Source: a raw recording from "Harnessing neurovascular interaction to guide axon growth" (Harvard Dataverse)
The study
The authors grow microvessels from human brain endothelial cells (hCMEC/D3) and pericytes in a collagen/hyaluronan gel, for use as guidance scaffolds in spinal cord repair. One part tests the vessels' barrier; no neurons are described in this assay.

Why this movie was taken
It is one of several stage positions recorded in one device, inferred to be a May 2017 pilot of the barrier assay, at about day 6 of culture. 4-kDa FITC-dextran is perfused through the gel, outside the vessels (3 µL/min by file name). Thrombin, used in some recordings to disrupt the barrier, is not mentioned for this one; culture condition is unknown. Grey is 488 nm fluorescence, which mixes pericyte GFP (bright cells) and dextran (diffuse); endothelial cells are unlabelled, and anything excluding dye looks dark. Single confocal plane, 1.24 µm/pixel, 76 frames about 40 s apart over 54 min, with pauses after frames 46, 52, 60 and 68. The field starts about 79 min into the session; perfusion onset is unrecorded. Limits: fixed contrast, detector saturation in up to 38% of the field, no registration, possible gel or focus drift, scan seams, and abrupt view changes at frames 67, 68, 71 and 72. The field need not contain a lumen.

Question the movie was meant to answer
How does dextran fluorescence change over time in the gel and inside any vessel lumens?

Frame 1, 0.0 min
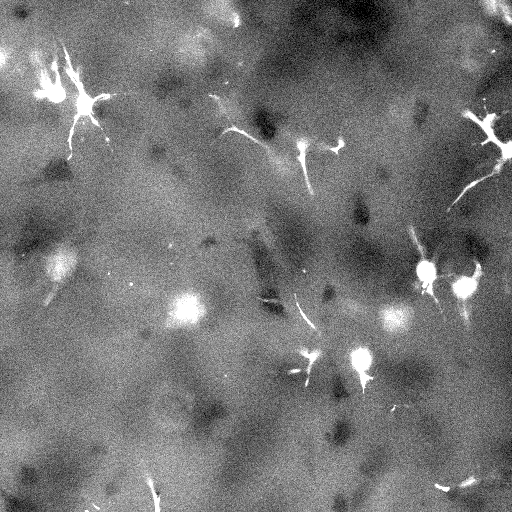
Human brain endothelial cells and pericytes share a collagen/hyaluronan gel here, a culture meant to assemble into capillary-like tubes. In brain microvessels generally, endothelial cells seal their borders with tight junctions, and pericytes on the outer wall help stabilise that barrier. FITC-dextran of 4 kDa is small enough to diffuse through the hydrated gel but should not readily cross intact membranes. A sealed lumen should therefore stay dark while the surrounding gel fills, and a leaky one should brighten toward the gel level.

Dextran has probably already reached this region, since the matrix between cells carries a diffuse, uneven signal, though out-of-focus GFP may add to it. The GFP-positive pericytes are embedded throughout: some are stellate with long branched processes, while others have rounded bodies and only one or a few extensions, perhaps still spreading or retracting. Blurred round bodies are probably pericytes above or below the plane. Compact dark patches, and one elongated dark strip near the centre touched by a thin pericyte process, exclude dye. They may be unlabelled endothelial cells, cords or lumens; the broader, softer shadows could be structures out of focus. No continuous, pericyte-wrapped tube is evident, so barrier function cannot yet be judged.

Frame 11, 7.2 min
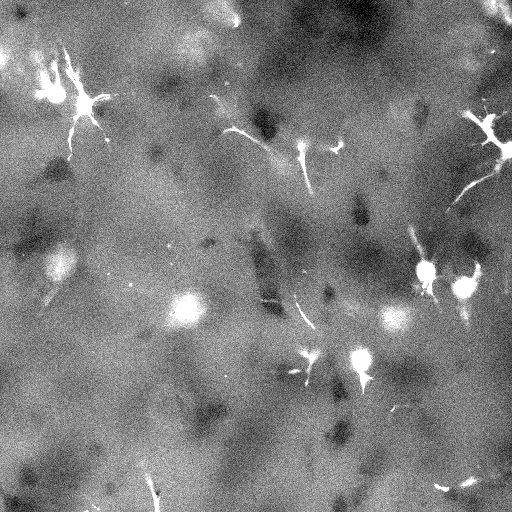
Dextran is still slowly filling the gel: between the cells the signal climbs by about a tenth over these seven minutes, in small steady increments and without an advancing front. The dimmer right-hand gel gains proportionally more than the brighter left, as expected if dye is still spreading through the matrix rather than the detector simply becoming more sensitive.

The sharp-edged dark bodies and the central strip stay darker than the gel. A 4-kDa FITC-dextran diffuses at about 135 µm²/s in solution (PMC3842966) and not much more slowly in a soft hydrated gel, so it should cross a cell-sized pocket of open gel in seconds. Their persistence favours membrane-bounded spaces: probably unlabelled cell bodies or, for the strip, an endothelial cord or sealed lumen. Intact cells exclude dextran too, so darkness alone does not prove a barrier.

The pericytes keep their positions and main branches, with no clear migration or retraction. A fine process still lies across the strip, which could be pericyte contact with an endothelial structure, but no wrapping is evident.

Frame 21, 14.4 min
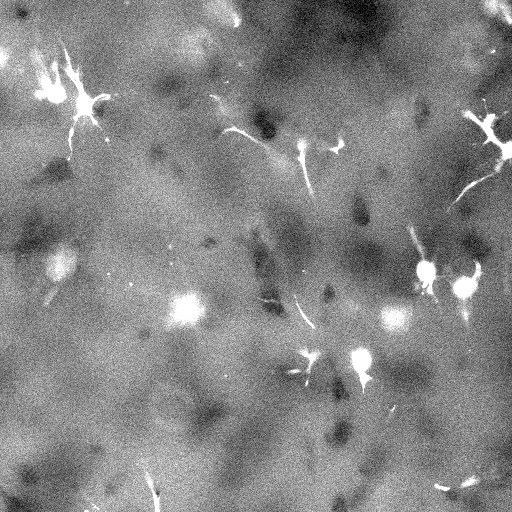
Dextran keeps seeping into the gel, adding roughly another tenth to its signal over these seven minutes with no visible front. This slow, even gain fits dye still equilibrating through the matrix. The compact dark bodies still exclude it: the large one near the upper centre stays at about a quarter of the surrounding gel. The teardrop-shaped body is less dark relative to the gel than at the start, either because dye-filled gel overlies it or because some dye has entered.

The central strip brightens only in step with the gel and remains patchy, with dark ends and a paler stretch between them, much as at the start. Dye entering one shared lumen should spread along its length, so this patchiness fits a cord of separate cells, or a structure tilting through the plane, better than a filling vessel. No leak is demonstrated.

The pericytes stay anchored. The faint link between the two neighbouring rounded pericytes was already present in the first frame and has not grown, and a faint horizontal arm of a small process among the lower cells is lost into the brighter gel. Neither change needs actin-driven remodelling, and the link does not establish a junction.

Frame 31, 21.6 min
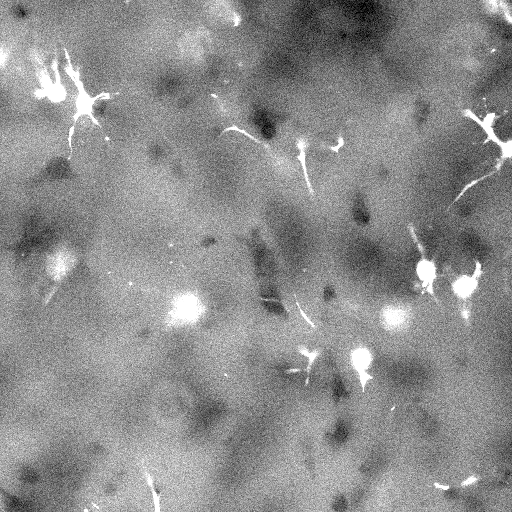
Dextran continues its slow accumulation in the gel, up by nearly another tenth in seven minutes, still with no front. The compact dark bodies do not follow it: the large one stays at about a quarter of the gel around it, which again fits intact membranes excluding the dye.

The central strip has not filled. Its upper part stays at about half the gel level, so it lightens only in proportion, as out-of-focus dye above and below would make it do. This also bears on the lumen idea: even barrier-enhanced hCMEC/D3 monolayers pass 4-kDa dextran at about 7 µm/min (PMC3623852), so a lumen as narrow as this strip, about 30 µm, should approach the gel level within minutes unless its wall were much tighter. Persistent darkness therefore favours cell bodies.

The faint link between the two rounded pericytes is hard to follow because the gel around it has become nearly as bright, and the lower process of one of them looks beaded, with a bright end beyond a thin neck. Pericytes could be reshaping these fine extensions, but brighter background and slight focus drift are at least as likely.

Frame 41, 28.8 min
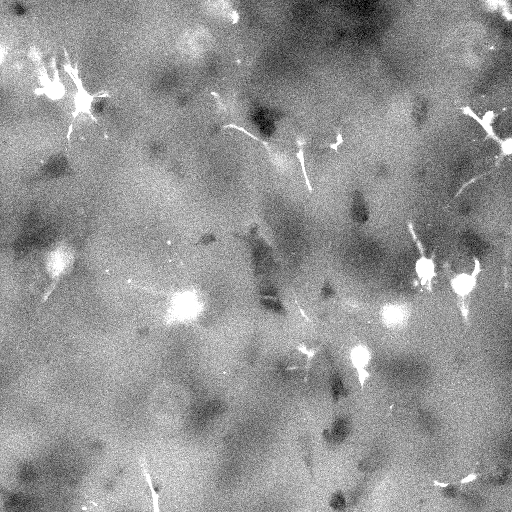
The pericytes are probably not retracting, even though several processes have faded: the long lower branch of the right-hand stellate cell, the lower branches of the left stellate cell, and the thin process beside the central strip. Most of this fading occurs together within the first minute or two, as the whole field shifts by about 4 µm, and then largely levels off, while other structures sharpen, including the tail of the blurred left-hand cell and a dark body at the lower edge. Because separate cells change at once, a small shift in focal plane explains this better than coordinated actin remodelling, and the new plane samples other parts of the same three-dimensional arbors.

Dextran in the gel goes on rising slowly, by about 7% over the interval, and the compact dark bodies still exclude it at this slightly different level. In the strip, the pericyte process now stands out between dark patches. It may cross the strip or lie between two unlabelled cells; contact is plausible, but wrapping or a lumen remains unproven.

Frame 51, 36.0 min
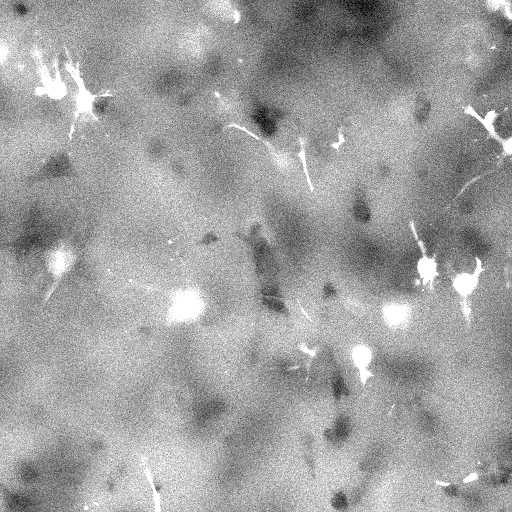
Dextran is entering the gel slightly faster than before, raising its signal by about 13% in seven minutes, but there is no sign of it filling the spaces that exclude it. The large compact body stays near a quarter of the gel level, and the upper part of the strip near half.

The unlabelled structures are outlined a little more clearly here. The dark body below the left stellate pericyte has tapered corners, and the central strip reads as dark along most of its length, with a small side projection near its upper end. Such outlines suit spread, membrane-bound cells, probably endothelial cells joined end to end in a cord, better than open lumens, though a sealed narrow lumen inside the strip cannot be excluded. The pericyte process across its lower end persists but looks thinner and fainter, probably from slight focus drift and the brighter background.

The pericytes keep their bodies and main branches; the whole field shifts together by a few micrometres, so this is gel or stage drift, not migration.

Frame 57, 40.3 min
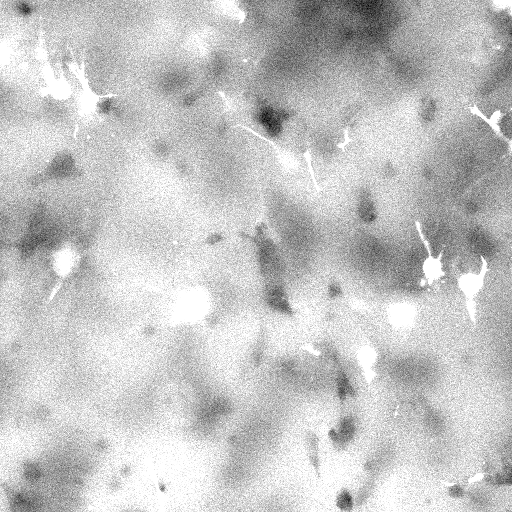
Dextran now accumulates in the gel much faster: after the slow climb so far, the signal rises by more than a third between about 37 and 40 min, roughly ten times the earlier rate. The lower gel leads the top of the field by only half a minute or so and there is no sharp front. The proportional gain is similar almost everywhere; the lower and left gel near saturation first largely because they were already brighter. The same cells stay recognisable in the plane, and another field of this device has not brightened in the same minutes, so a renewed or increased dye supply is more likely than focus drift or a detector change.

This gives a better exclusion test. The compact bodies and central strip stay clearly darker than the brightening gel. The strip pales mainly at its lower end, but out-of-focus dye above and below could cause that, and no filling spreads along it. Intact endothelial cells or a sealed lumen both remain possible.

The pericyte bodies stay in place apart from shared drift. The process crossing the strip and several other fine branches are lost, probably to slight defocus and the brighter background rather than retraction.

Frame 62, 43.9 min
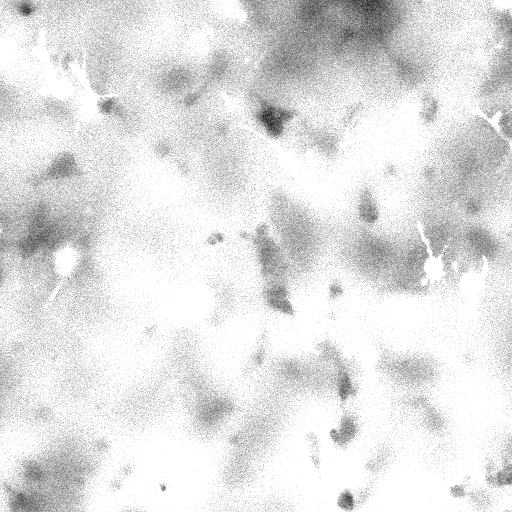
Dextran keeps accumulating in the gel, frame after frame without a sharp front, so the rise is a sustained increase in supply rather than a brief pulse. The gel in the lower half and around the central cells now reaches detector saturation, hiding any further gain there. The upper right is catching up, gaining about a third here, and the large shadow at the upper edge gains in proportion at least as fast. Dye supply therefore reaches these regions too; the shadow probably stays dim because dye-excluding or light-blocking structures lie out of plane.

The compact bodies hold their outlines against this stronger outside dye, which supports intact membranes. The central strip pales further, with its lower end still set apart from the upper part by a lighter gap. This fits separate endothelial cells in a cord, but out-of-focus dye could also create the gap; dye entering one open lumen should spread along it.

The pericytes are probably not retracting: their thin processes and blurred bodies vanish mainly where the surrounding gel saturates. Bright specks appearing between the two rounded pericytes could be process fragments or focus drift.

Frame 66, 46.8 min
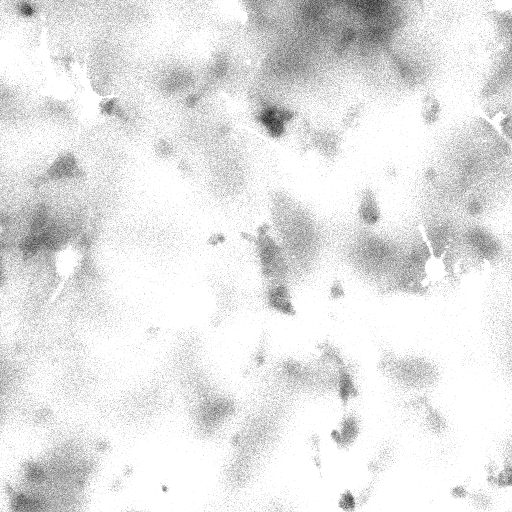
Dextran is still accumulating in the gel, but only slightly over these three minutes. Saturated gel spreads a little further around the right-hand pericytes and between the central dark bodies, while the unsaturated gel at the left and the upper shadow change little. Delivery may be approaching a new balance, although saturation hides any further gain in the brightest gel.

The large compact body and the teardrop-shaped one keep dark cores and outlines, as expected if intact membranes exclude the dye. Smaller, fainter bodies lose contrast, more likely because out-of-focus dye overlies them than because dye has entered. The central strip stays divided, with no brightening running along it, so a cord of separate cells remains more likely than a filling lumen. An oval body near the upper-right pericyte has a mottled, paler interior, but it was already so and does not fill progressively.

The right member of the rounded pericyte pair merges into the bright gel; its neighbour keeps its body and upper process, so loss of contrast, not retraction, probably explains this.

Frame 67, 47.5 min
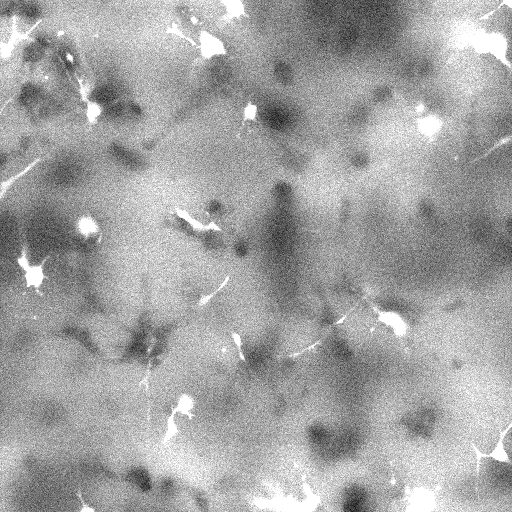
The optical plane has probably jumped to another depth, so neither pericyte migration nor dextran washout need explain this change. Nearly every sharp cell is replaced within one frame, yet the large upper shadow, the left-hand shadow and several dark patches keep their places; the large compact body is still there but blurred.

The gel signal drops by more than 40% and falls below saturation everywhere at once, far too evenly for clearance. Dextran may be less concentrated at this depth, or its light collected less efficiently. The 37–47 min rise was different: it built up over many frames while the same cells stayed in view, so a jump like this does not explain it.

Here GFP-positive pericytes are stellate, bipolar or rounded. An elongated one lies against dark bodies left of the strip, and a plump cell on the right sends a thin, broken-looking process between others, so contact with unlabelled endothelial cells is plausible. The strip is replaced by a soft shadow below a rounded dark top, and no pericyte-wrapped lumen is evident.

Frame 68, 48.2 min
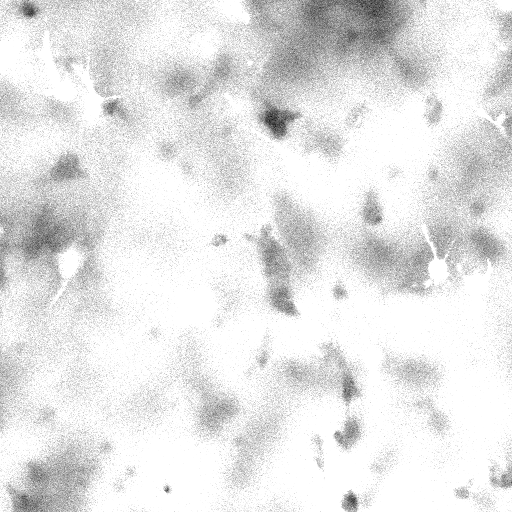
The same pericytes and unlabelled cells return within one frame, so the previous view was indeed a different depth and the culture itself had barely changed. The left stellate pericyte, the large compact body and the rounded pericyte with its upper process all reappear in their earlier arrangement.

The gel is saturated again, at the level it had before the jump, and dextran cannot have washed out and refilled so evenly in 40 seconds. With the same cells in view, the gel remains far brighter than before 37 min, so the accumulation of dye was real at this depth.

The compact and teardrop-shaped bodies still exclude dye, as intact cells would. The central strip also stays darker than the gel and ends in a taper, with no dye filling along it. Below and to its right, two dark bodies appear joined by a thin neck, perhaps endothelial cells in contact. These outlines favour cells or short cords, but a sealed lumen remains unproven.

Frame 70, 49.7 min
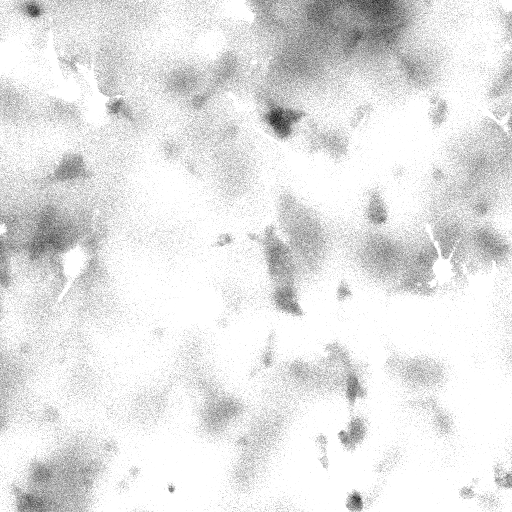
The gel has reached a near-steady state: over these 90 seconds dextran neither rises nor clears measurably. This supports a slow approach to balance after the earlier accumulation, although the saturated gel could hide a further gain. The gel around the large upper shadow and at the far left, which is still below saturation, is the better guide, and it shows no sustained trend.

The compact and teardrop-shaped bodies keep dark interiors, and the central strip neither fills nor brightens along its length, so its membranes probably still exclude dye. The two dark bodies below it remain joined by their thin neck, which makes a chance noise pattern less likely, but not overlap at different depths.

A fine bright process, probably from a pericyte, runs close beneath the large compact body; contact is plausible, wrapping is not shown. The rounded pericyte's upper process looks slightly more beaded, but pericytes and dark bodies all shift together by about 6 µm, so gel or stage drift explains the movement better than migration.

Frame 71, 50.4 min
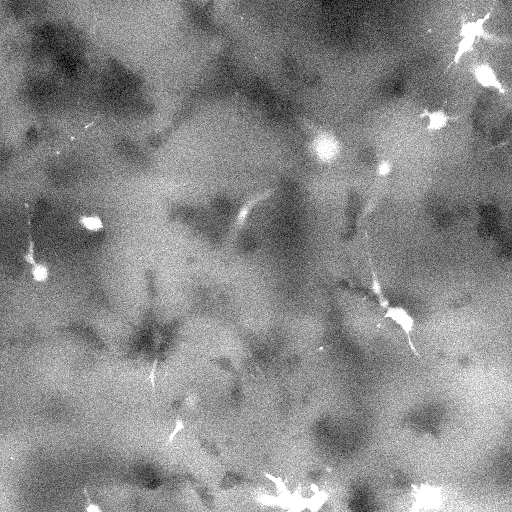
The optical plane has probably jumped to another depth again, so the cells and dye themselves need not have changed. The sharp pericytes are replaced within 40 seconds, yet the upper, left-hand and lower-left shadows keep their places. The view overlaps the 47.5 min one but is probably not the same depth: the gel is dimmer by about a quarter, the large compact body is gone, and some pericytes differ. An elongated pericyte lies near dark bodies left of the soft central shadow, and a broken-looking process runs between a small rounded cell and a bipolar pericyte on the right. The gel drops below saturation everywhere at once, too evenly for dextran washout.

That unsaturated gel shows the dye-excluding structures better. A thin, dark, branched extension, probably from an endothelial cell, reaches the process of the bipolar pericyte at the lower right, and a star-shaped dark body sits beside a fine pericyte process. Both suggest close association, though not wrapping. Soft dark bands meet in an inverted V above the centre and could be a branching endothelial cord out of focus. Because all remain darker than the gel, exclusion continues here, but no lumen is resolved and barrier function stays untested.

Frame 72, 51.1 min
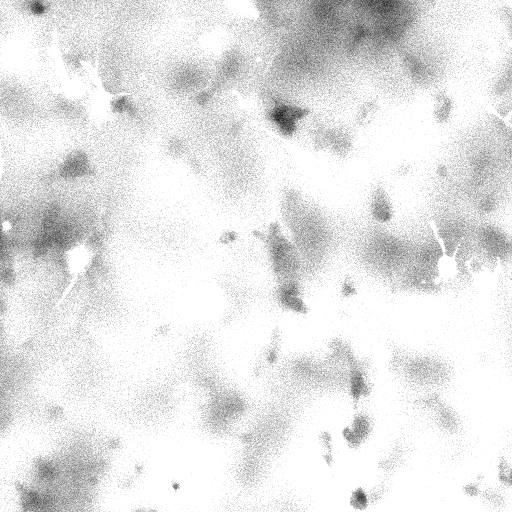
The culture itself has barely changed: the earlier optical plane returns within 40 seconds, with the left stellate pericyte, the rounded pericyte with its upper process and the compact dark bodies in their former arrangement. The gel saturates again at once, too evenly for fresh dextran delivery. This second round trip shows that the brightness difference goes with depth, through either dye concentration or light collection. Dextran remains high in this plane, but saturation hides any further gain.

The compact and teardrop-shaped bodies still exclude dye, as intact cells would. The central strip keeps its tapered lower end and does not fill along its length; a narrow bright line beside it could be a pericyte process or a sliver of dye-filled gel. Below it, the two dark bodies still appear linked by a faint neck, so endothelial contact remains plausible. A small dark body lies directly against the left stellate pericyte, one of whose processes passes along its upper edge. This suggests close association, but neither wrapping nor a lumen is shown.

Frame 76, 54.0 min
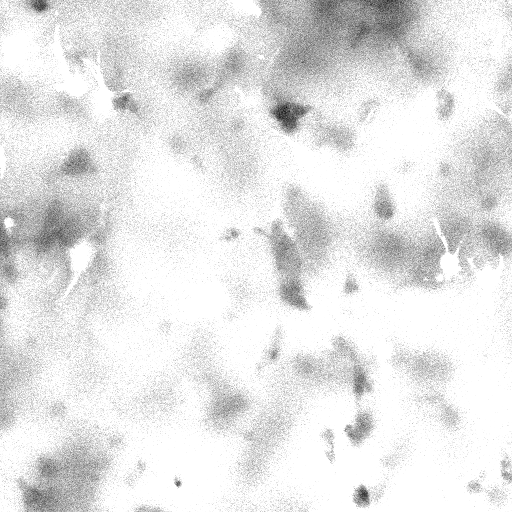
The culture ends in near-steady state: over these three minutes dextran neither rises nor clears measurably in the gel that is still below saturation, around the upper shadow and at the far left. Saturation could still hide a gain elsewhere.

The compact and teardrop-shaped bodies and the central strip remain dark against the gel, and no dye runs along the strip, so intact membranes probably still exclude it. The two dark bodies below keep their faint neck, consistent with endothelial cells in contact.

The left stellate pericyte's upper process looks thinner, the left rounded pericyte's lower process broader at its base, and the bright line beside the strip shorter and patchier. Separate cells change together while the whole field shifts slightly, so gel or focus drift explains this better than remodelling.

Over the movie, dextran rose slowly in the gel from the start, much faster from about 37 min, and then levelled off. Without a resolved lumen, exclusion shows intact cells rather than a tested vessel barrier.

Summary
Brain endothelial cells (unlabelled) and GFP-positive pericytes share a hydrated gel that 4-kDa dextran can permeate, while intact cell membranes should exclude it. From 0 to about 36 min the gel signal climbed slowly and steadily, by about 60% in all, with the dimmer right side gaining proportionally most. From about 37 min it rose roughly ten times faster and saturated much of the field by 43.9 min. It slowed by about 47 min, and the unsaturated gel was flat to 54.0 min. Three other fields of the device also rose slowly and then faster, but the fast phase began up to about 10 min later, so spreading dye supply explains it better than a detector change. What altered the supply is unrecorded. Brief views of other depths (47.5 and 50.4 min) were much dimmer, so signal also depends on plane.

The compact dark bodies and the central strip stayed darker than the gel throughout, probably as intact endothelial cells or a short cord. Pericyte bodies and main branches moved only with the drifting field, about 25 µm in all. Their fine processes faded and sharpened, more likely through focus and bright background than remodelling. No pericyte-wrapped lumen was resolved.

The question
The movie answers this partly. In the gel, dextran rose slowly from 0 to about 36 min, fast from about 37 to 44 min, then levelled off where it could still be measured; compare 0.0, 36.0, 43.9 and 54.0 min. Saturation hides the full size of the fast rise and its true plateau.

For lumens there is no clear answer, because none was identified. The strip's upper part stayed near half the gel level until the gel saturated, while its lower end and the teardrop-shaped body lightened relative to the gel. Overlying dye can explain this, but slow entry cannot be excluded. No dye ran along the strip. hCMEC/D3 monolayers pass 4-kDa dextran at about 7 µm/min (PMC3623852), so a lumen this narrow should fill within minutes unless unusually tight. Lasting darkness therefore points to cell bodies, and neither a sealed nor a leaky vessel barrier is demonstrated.

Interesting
1. Several dark bodies lie in a column below and beside the central strip, two of them linked by a thin neck visible from about 40 to 54.0 min. They could be endothelial cells joining into a cord. Confidence is moderate that they are cells and low that they are joined. Z-stacks with CD31 and VE-cadherin staining would test it.

2. A dark body lies against the left stellate pericyte. It is faint at 0.0 min, darkens gradually against the brightening gel, and more so with the small focus shift near 22–23 min. It could be an endothelial cell in contact. Close association is moderately likely; arrival during the movie is not supported. Drift-corrected 3D imaging with labelled endothelium and N-cadherin staining would help.

3. Oval bodies near the upper-right pericyte have paler, mottled interiors. The clearest was already mottled by 36.0 min and kept about 70% of the nearby gel's brightness from 0.0 min, so it did not fill progressively. In other collagen cultures, intracellular vacuoles in endothelial cells fuse to form lumens (PMC5598984); damaged membranes or overlying dye could look similar. Confidence is low. High-resolution stacks with a membrane label, a viability dye and dextran of another colour would separate these.

